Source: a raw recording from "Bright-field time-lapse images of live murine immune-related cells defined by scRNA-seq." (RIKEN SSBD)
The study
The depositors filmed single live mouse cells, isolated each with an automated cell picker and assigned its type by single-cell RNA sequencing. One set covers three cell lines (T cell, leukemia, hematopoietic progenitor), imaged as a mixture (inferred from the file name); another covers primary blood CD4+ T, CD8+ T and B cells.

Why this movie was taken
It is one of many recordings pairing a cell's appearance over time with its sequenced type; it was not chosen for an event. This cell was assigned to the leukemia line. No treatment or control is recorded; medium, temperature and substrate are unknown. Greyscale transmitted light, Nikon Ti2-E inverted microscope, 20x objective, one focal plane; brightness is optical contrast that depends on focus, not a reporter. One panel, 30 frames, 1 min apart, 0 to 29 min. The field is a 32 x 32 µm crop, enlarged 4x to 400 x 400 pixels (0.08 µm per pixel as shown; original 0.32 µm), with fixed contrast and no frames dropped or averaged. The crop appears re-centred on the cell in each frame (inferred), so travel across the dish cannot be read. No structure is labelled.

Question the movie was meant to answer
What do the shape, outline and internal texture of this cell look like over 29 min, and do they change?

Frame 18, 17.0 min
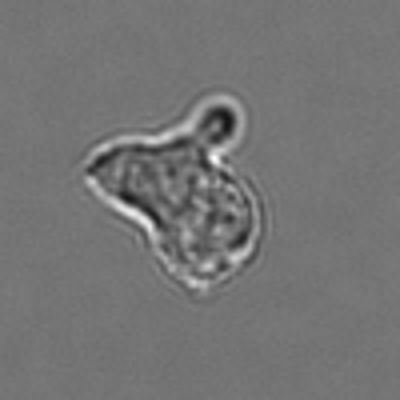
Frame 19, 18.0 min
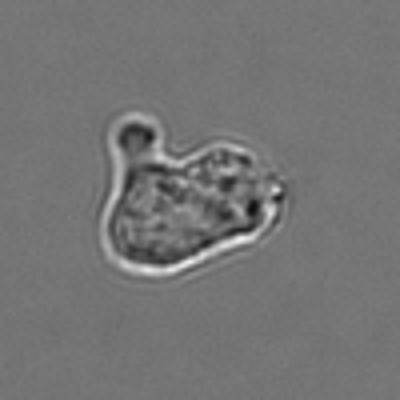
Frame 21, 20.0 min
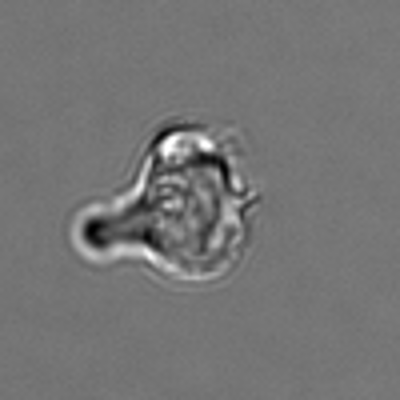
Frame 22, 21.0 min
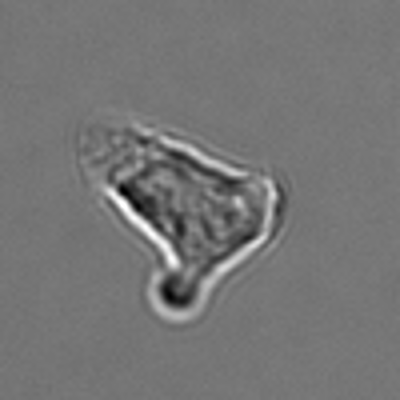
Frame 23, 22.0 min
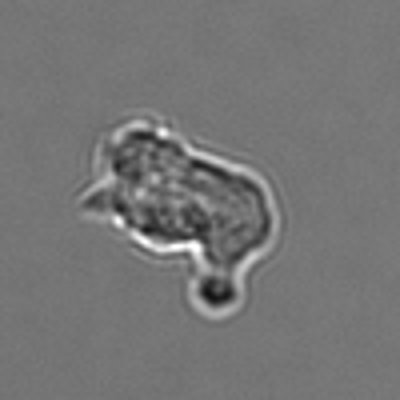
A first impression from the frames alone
The tail axis turns the same way for ten successive minutes, giving about one net revolution over the movie. By-eye estimates of the knob's direction from the body centre (error about 10 degrees) go from roughly 30 degrees at 16 min to about 350 degrees at 26 min, with every one-minute step in the same sense as seen in the image. Over the whole movie the net turn is about 360 degrees. Turning slows but continues as the cell nears its stall, so it is not simply a by-product of fast travel. The notes describe a loop but not this unbroken sign or the full net revolution. It could be an intrinsic left-right bias of the actomyosin cortex, a lasting off-axis front, or chance persistence in one cell (inference).

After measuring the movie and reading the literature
A crawling cell loops; its tail follows
In one movie, a crawling mouse leukemia cell made a single tight loop and its tail knob swung round behind it much like a towed trailer; why the cell kept turning the same way is untested, and chance in one cell is not excluded.

Why this cell turned one way was not tested: there is no perturbation, no marker, image handedness is unknown, and only three cells had a trackable tail knob. What follows is what was seen.

The cell is a polarized, crawling leukemia cell with a ruffling front and a dark knob on a neck at its rear, probably a uropod (inferred from shape). From 16 to 26 min the knob direction advances from 30 to 353 degrees in ten positive steps, with four body-centre definitions and a neck-based angle. The main measure then reverses by 15 degrees. Net turn over the movie is 369 degrees, but only about 43 accumulate before 16 min, with mixed signs: the 'revolution' is one episode. Crop re-centring cannot rotate the axis, so it is not a processing artefact.

The crop hides travel, but faint background texture registers successive frames (closure in 26 of 26 triplets). The cell crawls about 5.8 µm per minute, mostly one way, then makes a tight loop and recrosses its path. A trailer model, with the knob dragged 8.2 µm behind the body, predicts its angle (18 degrees rms; net 365 against 370). One-step predictions correlate with the measured turns in both cells where this could be tested, r = 0.83 and 0.66, and reverse sign when travel is reversed. The fit is imperfect: step predictions sum to 262 degrees in the run against 322 measured, and a swing at 13 min is missed. Still, turning near the stall does not show independence from travel, because the model predicts those turns too.

Why did the path loop? An unbiased random walk using this cell's pre-loop turns gives a run of ten or more in 22% of simulations and a net this large in 6.5%, but the ten-minute swing in only 1.6%, in a window chosen after looking. If cells zigzag as amoebae do, it is rarer still, 0.2%. During the loop travel leads the tail axis by about 42 degrees on one side, against 6 before, yet successive path turns share sign in only 5 of 9 pairs. A temporary off-axis front is therefore possible; chance remains my first choice at about 60%. The other two knob cells do not repeat it: net -41 and +60 degrees, longest runs five and four. A chiral cortex is unsupported but not excluded.

The record has no motility analysis. The nearest paper opened notes that neutrophils often steer their existing front through a U-turn; population studies report clockwise bias in Dictyostelium and zigzag turning in Dictyostelium and microglia. What is new is one measured example. Recovering paths across the dataset and counting left and right turns would decide.

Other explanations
1. Transient off-axis front from an internal asymmetry or memory, about 22%. For: the 42 deg same-side lead; 1.6% null for the swing. Against: such a lead is expected in any turn; path turns alternate in sign often (5 of 9 same); one episode.
2. Intrinsic left-right (chiral) cortex bias, about 7%. For: ten same-sign steps. Against: net about +43 deg with mixed signs before 16 min; the other two knob cells net -41 and +60 deg. Untested: handedness across cells.
3. External cue (old trail, neighbour, gradient), about 8%. For: the loop recrosses its own path. Against: no cue visible; one crossing proves nothing. Untested.
4. Flow or passive rotation, about 2%. Against: the cell moves knob-last round a loop.
5. Tracking or centring artefact, about 1%. Against: five angle definitions; crop re-centring cannot rotate the axis.

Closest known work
Nearest: PMC8595366 (passages read), neutrophil-like HL60; its introduction states that polarized neutrophils often steer the original front through a U-turn instead of repolarizing. Same: stable rear, front steers round. Differs: cell type, attractant-driven. Left as new: only a measured example in one cell of a mouse leukemia line, with path and knob angle.
PMC5736583 (passages read): Dictyostelium clockwise bias of about 0.8 deg/min, tested across cultures. Differs: small population bias; here about 32 deg/min in one episode.
PMC2358978 (passages read): unstimulated Dictyostelium; opposite-sign successive turns favoured 2.1 to 1. Differs: opposite tendency, other organism.
PMC3110194 (passages read): zigzag preference in microglia with tail-like rears, whose shape did not noticeably correlate with speed or direction. Differs: tail shape, not tail angle.
PMC9763939 (not opened; opening seen): leukemic B-cell amoeboid migration, automated tracking; turning not checked.

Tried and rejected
- The unconstrained knob detector failed at 6, 9 and 16 min, a check still at 6 min; fixed with continuity. A check's statistics over the whole movie include that bad frame and are not used.
- The automatic tracker failed in plate11_57; knob positions were hinted by hand. Absolute dish paths for it and plate13_19 have unlinked jumps and are not used; only well-registered one-minute pairs (z above 6.5) of plate13_19 are used.
- My first null drew turns partly from the loop itself, which favoured chance. Repeated with pre-loop turns only: the swing becomes rarer (1.6%), so I lowered the chance reading from 75% to 60%.
- The first reader's argument that turning near the stall rules out travel as the cause is not supported: the cell moved 2.7 to 11.8 um per step from 22 to 26 min, and the model predicts 25, 23, 12 and 19 deg against 10, 15, 16 and 20 measured.
- The source of the background texture (sensor, optics or dish) was not determined.

